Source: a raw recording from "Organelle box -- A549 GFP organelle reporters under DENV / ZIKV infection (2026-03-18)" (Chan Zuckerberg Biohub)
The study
An imaging collection of live A549 human lung adenocarcinoma cells. Each well carries one GFP-tagged organelle marker and is either uninfected or given dengue or Zika virus. Cells were imaged in 3D every 6 h on a spinning-disk confocal.

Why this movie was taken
It is one of nine fields from the Zika well D4 with GFP-tagged ATG101, a marker for autophagosome formation sites. Dengue (well C4) and uninfected (wells A4, B4) fields with the same layout and fixed contrast serve for comparison. Left panel: GFP, maximum projection, gamma 0.7; the projection may not span the whole cell depth and the brightest parts can saturate. Right panel: label-free phase reconstructed from brightfield, one plane. There are only 4 frames, at 0, 6, 12 and 18 h after the first frame; filming began a few hours after virus was added, and the dose is not given. Scale: 0.353 µm per pixel. No channel shows which cells are infected. Cells can move, divide or detach unseen between frames. Bleaching, drift and focus were not corrected. Fields of one well may overlap and are not independent replicates.

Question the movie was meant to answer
Do the amount and distribution of the ATG101 signal, and the number and shape of the cells, change over 18 h in a Zika-exposed well, and if so how?

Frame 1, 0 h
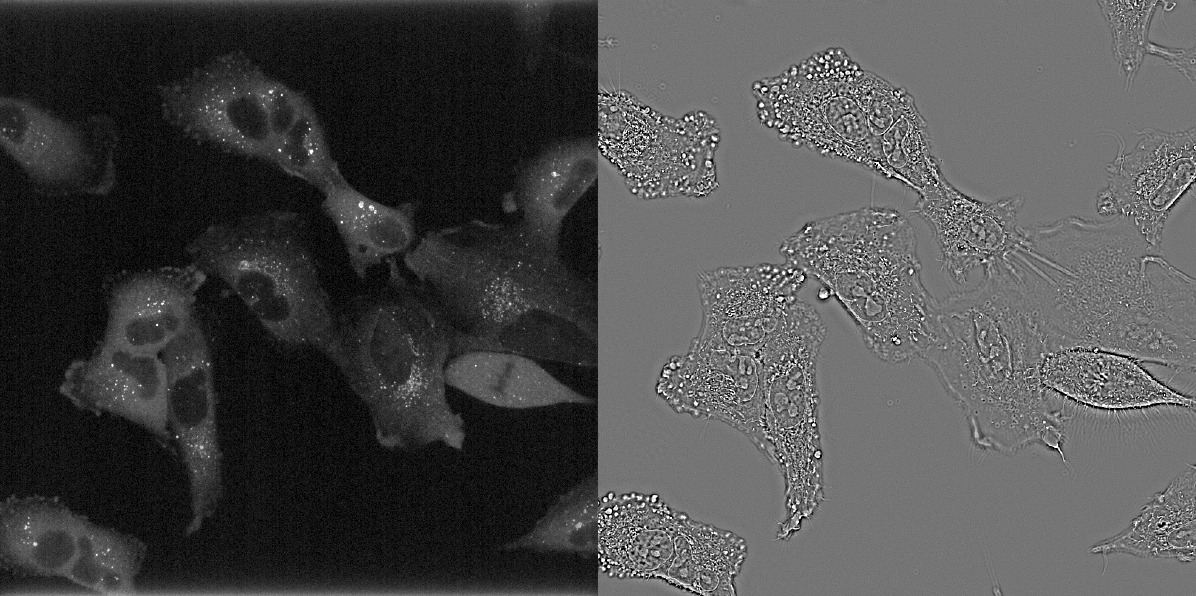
ATG101 is a subunit of the ULK1 complex (with ULK1, ATG13 and FIP200), which starts autophagy. Work in other cells shows the complex is largely cytosolic when idle and gathers briefly into puncta on ER-associated sites when mTORC1 activity falls, seeding the membrane that becomes an autophagosome. Zika virus remodels the ER into replication sites and is reported to stimulate autophagy through NS4A and NS4B, while its protease cleaves the ER-phagy receptor FAM134B. The movie asks whether the ATG101 pool and the cells themselves change as exposure continues.

At this first time point, hours after virus addition, most cells are spread and attached, and they hold ATG101 as a cytoplasmic haze largely excluded from nuclei, plus puncta. The puncta vary between neighbours: some cells have scattered spots, two or three have dense clusters beside the nucleus, and one has a few larger bodies. They may be initiation sites, but clustered or large ones could also be lysosomal or reporter aggregates. One compact cell, held by retraction fibres, excludes ATG101 from a central bar, probably a metaphase plate. Several cells carry rounded blebs or vesicles along their margins, possibly early stress, but not specific to infection. Infected cells cannot be identified.

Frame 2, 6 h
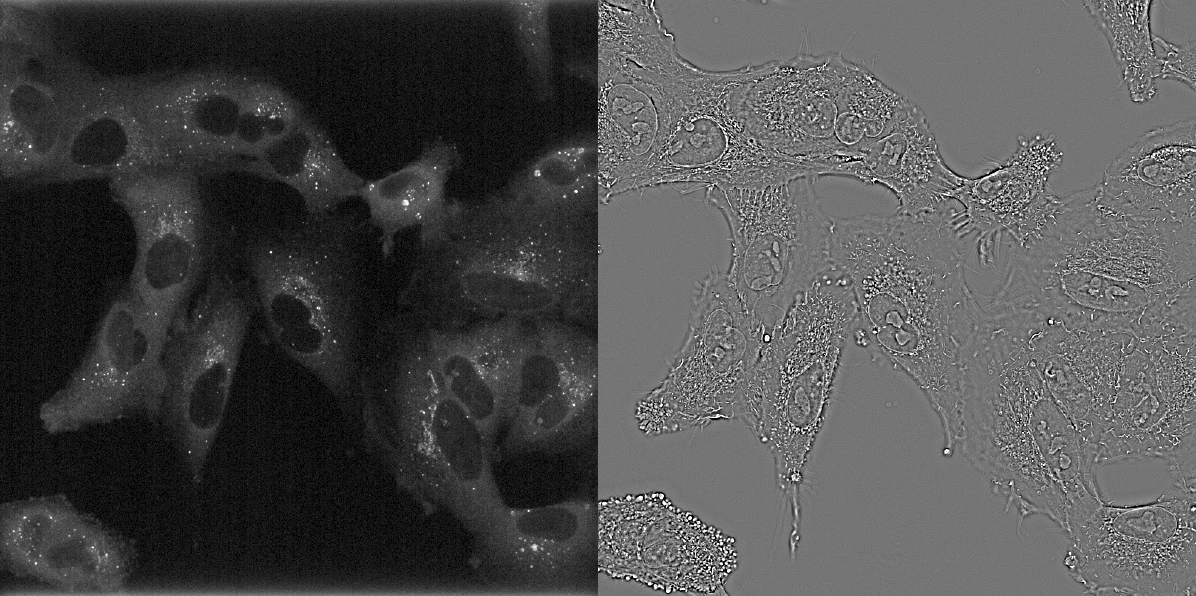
The cells are spreading and dividing rather than dying, and cell cover rises from about 50% to 63% of the field. Most of the margin blebs noted at 0 h have gone and the cells lie flatter, so that state was largely reversible, perhaps recovery from handling; the lower-left cell still carries them. The compact mitotic cell is gone, and two flat, adjacent interphase cells near its position are probably its daughters, which would support the metaphase reading. Cells at the upper left now abut the multinucleate group, probably by migration.

ATG101 stays cytosolic and excluded from most nuclei. Its puncta have regrouped beside the nucleus in a few cells, notably in the left-hand group, but across the field they lie no closer to nuclei (about 6–7 µm) and are no more one-sided than before. In one lower-right cell they form threads, and the probable same cell already had a curved thread beside its nucleus at 0 h. ULK1-complex puncta elsewhere last only about 3 min (ATG13; PMC7138195), so a lasting thread or cluster may reflect repeated initiation, or ATG101 or its reporter held on Golgi-near or endolysosomal membranes. The haze falls in some cells and rises in others, with little net change, so the pool is not clearly depleted. Nothing here is specific to Zika.

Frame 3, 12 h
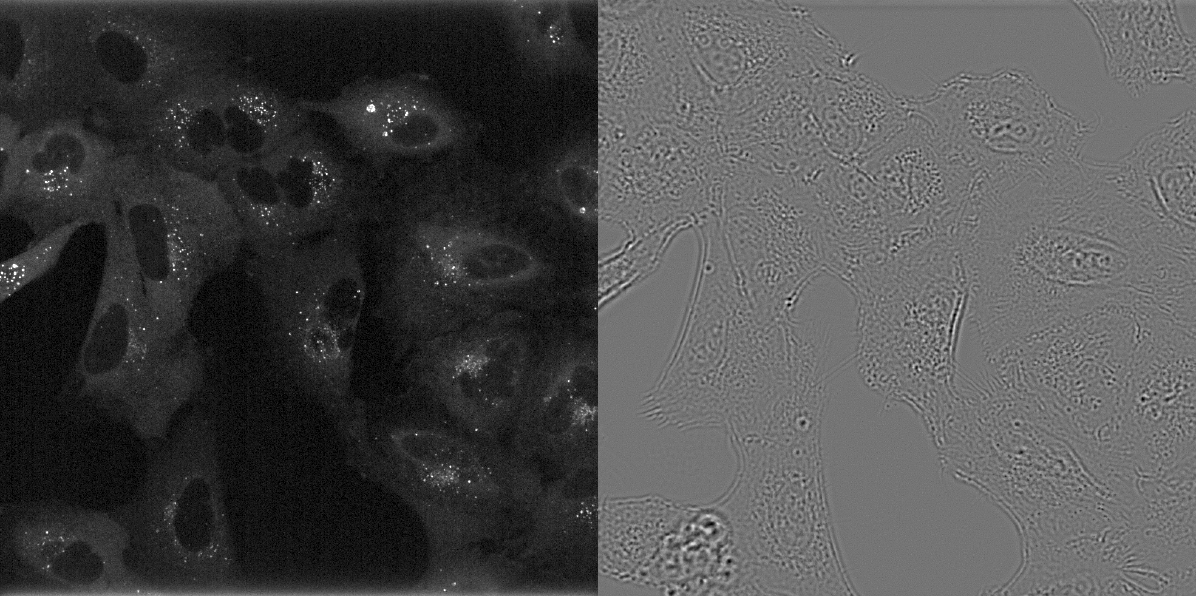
The cells keep spreading and moving together, and the field shows no net cell loss; they now cover about 73% of it. The small cell at the upper right, narrow and tethered by retraction fibres at 6 h, is now flat and broad, and the gap between the upper group and the cells below has narrowed, while an open space remains below the central cell. At the left edge a narrow, bright cell with large puncta stretches into view, less spread than its neighbours.

ATG101 remains largely outside nuclei, but its haze around them is about 40% dimmer than at 6 h, while puncta are more one-sided and form tighter juxtanuclear groups in several cells. The number of puncta has not risen. Some ATG101 may have moved onto membranes, but thinning, bleaching or a focus change could also lower the haze; phase contrast has roughly halved in this frame. In the central cell, puncta now form a ring beside the nucleus, possibly around the centrosome-Golgi region or a vacuole. The upper-right cell, probably the same one, still carries a large bright body after 6 h, which favours an aggregate or endolysosomal store there over an initiation site.

The lower-left cell has large refractile bodies in place of its margin blebs, perhaps vacuoles or surface blebs. Zika can cause vacuolation, but uninfected fields also contain cells with clustered refractile bodies, so these do not indicate infection.

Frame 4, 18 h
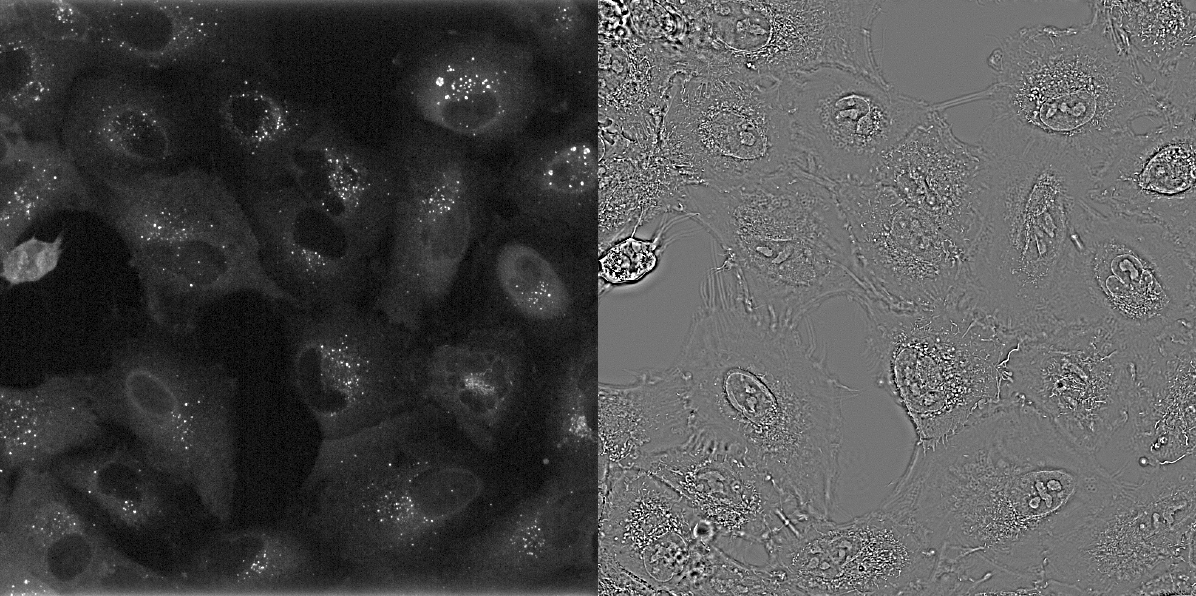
The cells are still growing and attached, now covering about 80% of the field, with no sign of widespread death. Where one broad cell lay on the right, two smaller ones now sit with a short rod between them, so they are possibly its daughters; similar rods lie beside lower-left cells, so the rod alone does not prove a midbody. Both show nearly as much ATG101 haze over the nucleus as beside it. Trapping of cytosolic protein as nuclear envelopes re-formed could do this, but the broad cell already had weak exclusion, and flat cells outside the pair look the same, so cytoplasm above the nucleus is at least as likely.

ATG101 still concentrates in juxtanuclear puncta, and large puncta are more numerous than at 12 h. The haze does not dim further and has recovered in several cells, so the 12 h drop was not simply bleaching. The upper-right cell keeps its large body and has more, larger puncta around it, while a lower-right cell keeps its dense cluster; both fit long-lived stores better than brief initiation sites. The central cell's ring has opened into a looser group that still fills the hollow beside its nucleus.

At the left edge, the narrow cell has probably shrunk into a compact body on retraction fibres. Its ATG101 is bright and patchy, without the smooth haze and clear bar of the 0 h mitotic cell, so dying is likelier than mitosis. The lower-left cell has lost part of its refractile cluster but keeps some beside the nucleus, and a new refractile group has appeared at the upper-left corner. Uninfected fields contain similar bodies, so these do not reveal Zika infection.

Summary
ATG101 belongs to the ULK1 complex, which in other cells is mostly cytosolic and gathers briefly on ER-associated sites to start autophagosomes. Here the reporter stayed mainly cytosolic, while its punctate pool became more prominent and, from 12 h, more one-sided around the nucleus.

At 0 h most cells held ATG101 as haze with scattered puncta, though a few already had dense juxtanuclear clusters and one a thread. Many carried margin blebs, and one was probably in metaphase. By 6 h most blebs had gone and probable daughters lay near the mitotic cell's position, but puncta were arranged much as before. At 12 h the haze was dimmer, in a frame with altered phase focus, and clusters were tighter, with a ring in the central cell. At 18 h the haze had partly recovered, large puncta were more numerous, and another possible daughter pair had appeared.

The cells spread, divided and filled gaps throughout. Only one, at the left edge, ended as a compact body, more likely dying than in mitosis. The stable clusters fit ATG101 or its reporter being held on membranes or in aggregates at least as well as ongoing initiation.

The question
Yes, both changed, but the movie cannot attribute this to Zika.

Cells in view rose from about 15 at 0 h to about 25 at 18 h, through probable divisions and migration, and cover rose from about 50% to 82% of the field. Shape shifted from blebbed and compact to broad and flat, mostly between 0 and 6 h. Total ATG101 signal in the field did not fall; it tracked the larger cell cover, with a dip at 12 h. Puncta stayed about 6–7 µm from nuclei but became more one-sided at 12 and 18 h, and their share of the signal rose from about 4% to 7%.

Two other fields of the Zika well also showed a rising share of signal in puncta. One dengue field rose slightly; two uninfected fields stayed flat or, by another way of measuring, one rose modestly. This hints at more punctate ATG101 after Zika, but one Zika well cannot separate virus from well-to-well differences. Spreading, puncta, margin blebs and refractile bodies also occur without virus. Little death by 18 h does not exclude infection: wild-type A549 cells given low-dose Zika kept their confluency for six days, protected by RIG-I (PMC7349056). Replicate wells and an infection marker are needed.

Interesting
1. A large bright ATG101 body appears in probably the same upper-right cell in all four frames, with more large puncta around it at 18 h. It could be a reporter aggregate or an endolysosomal store; I am fairly confident it is not a brief initiation site. Test with LAMP1, p62 and FIP200 staining, FRAP, and minute-scale imaging.

2. ATG101 is weakly excluded from the nucleus in flat cells from 0 h onward, and in more of them at 18 h as more cells flatten. The possible daughters at 18 h are no exception, so trapping at division is not needed; haze above a flat nucleus in the projection is likelier, and nuclear entry is possible. Confidence is moderate. Test with single optical sections and a nuclear marker.

3. Several cells have paired, lobed or multiple nuclei, already at 0 h, and uninfected fields show them too. Failed cytokinesis or the varied ploidy of A549 cells is likelier than an early Zika effect. Test with DNA and membrane labels, counting against uninfected wells.

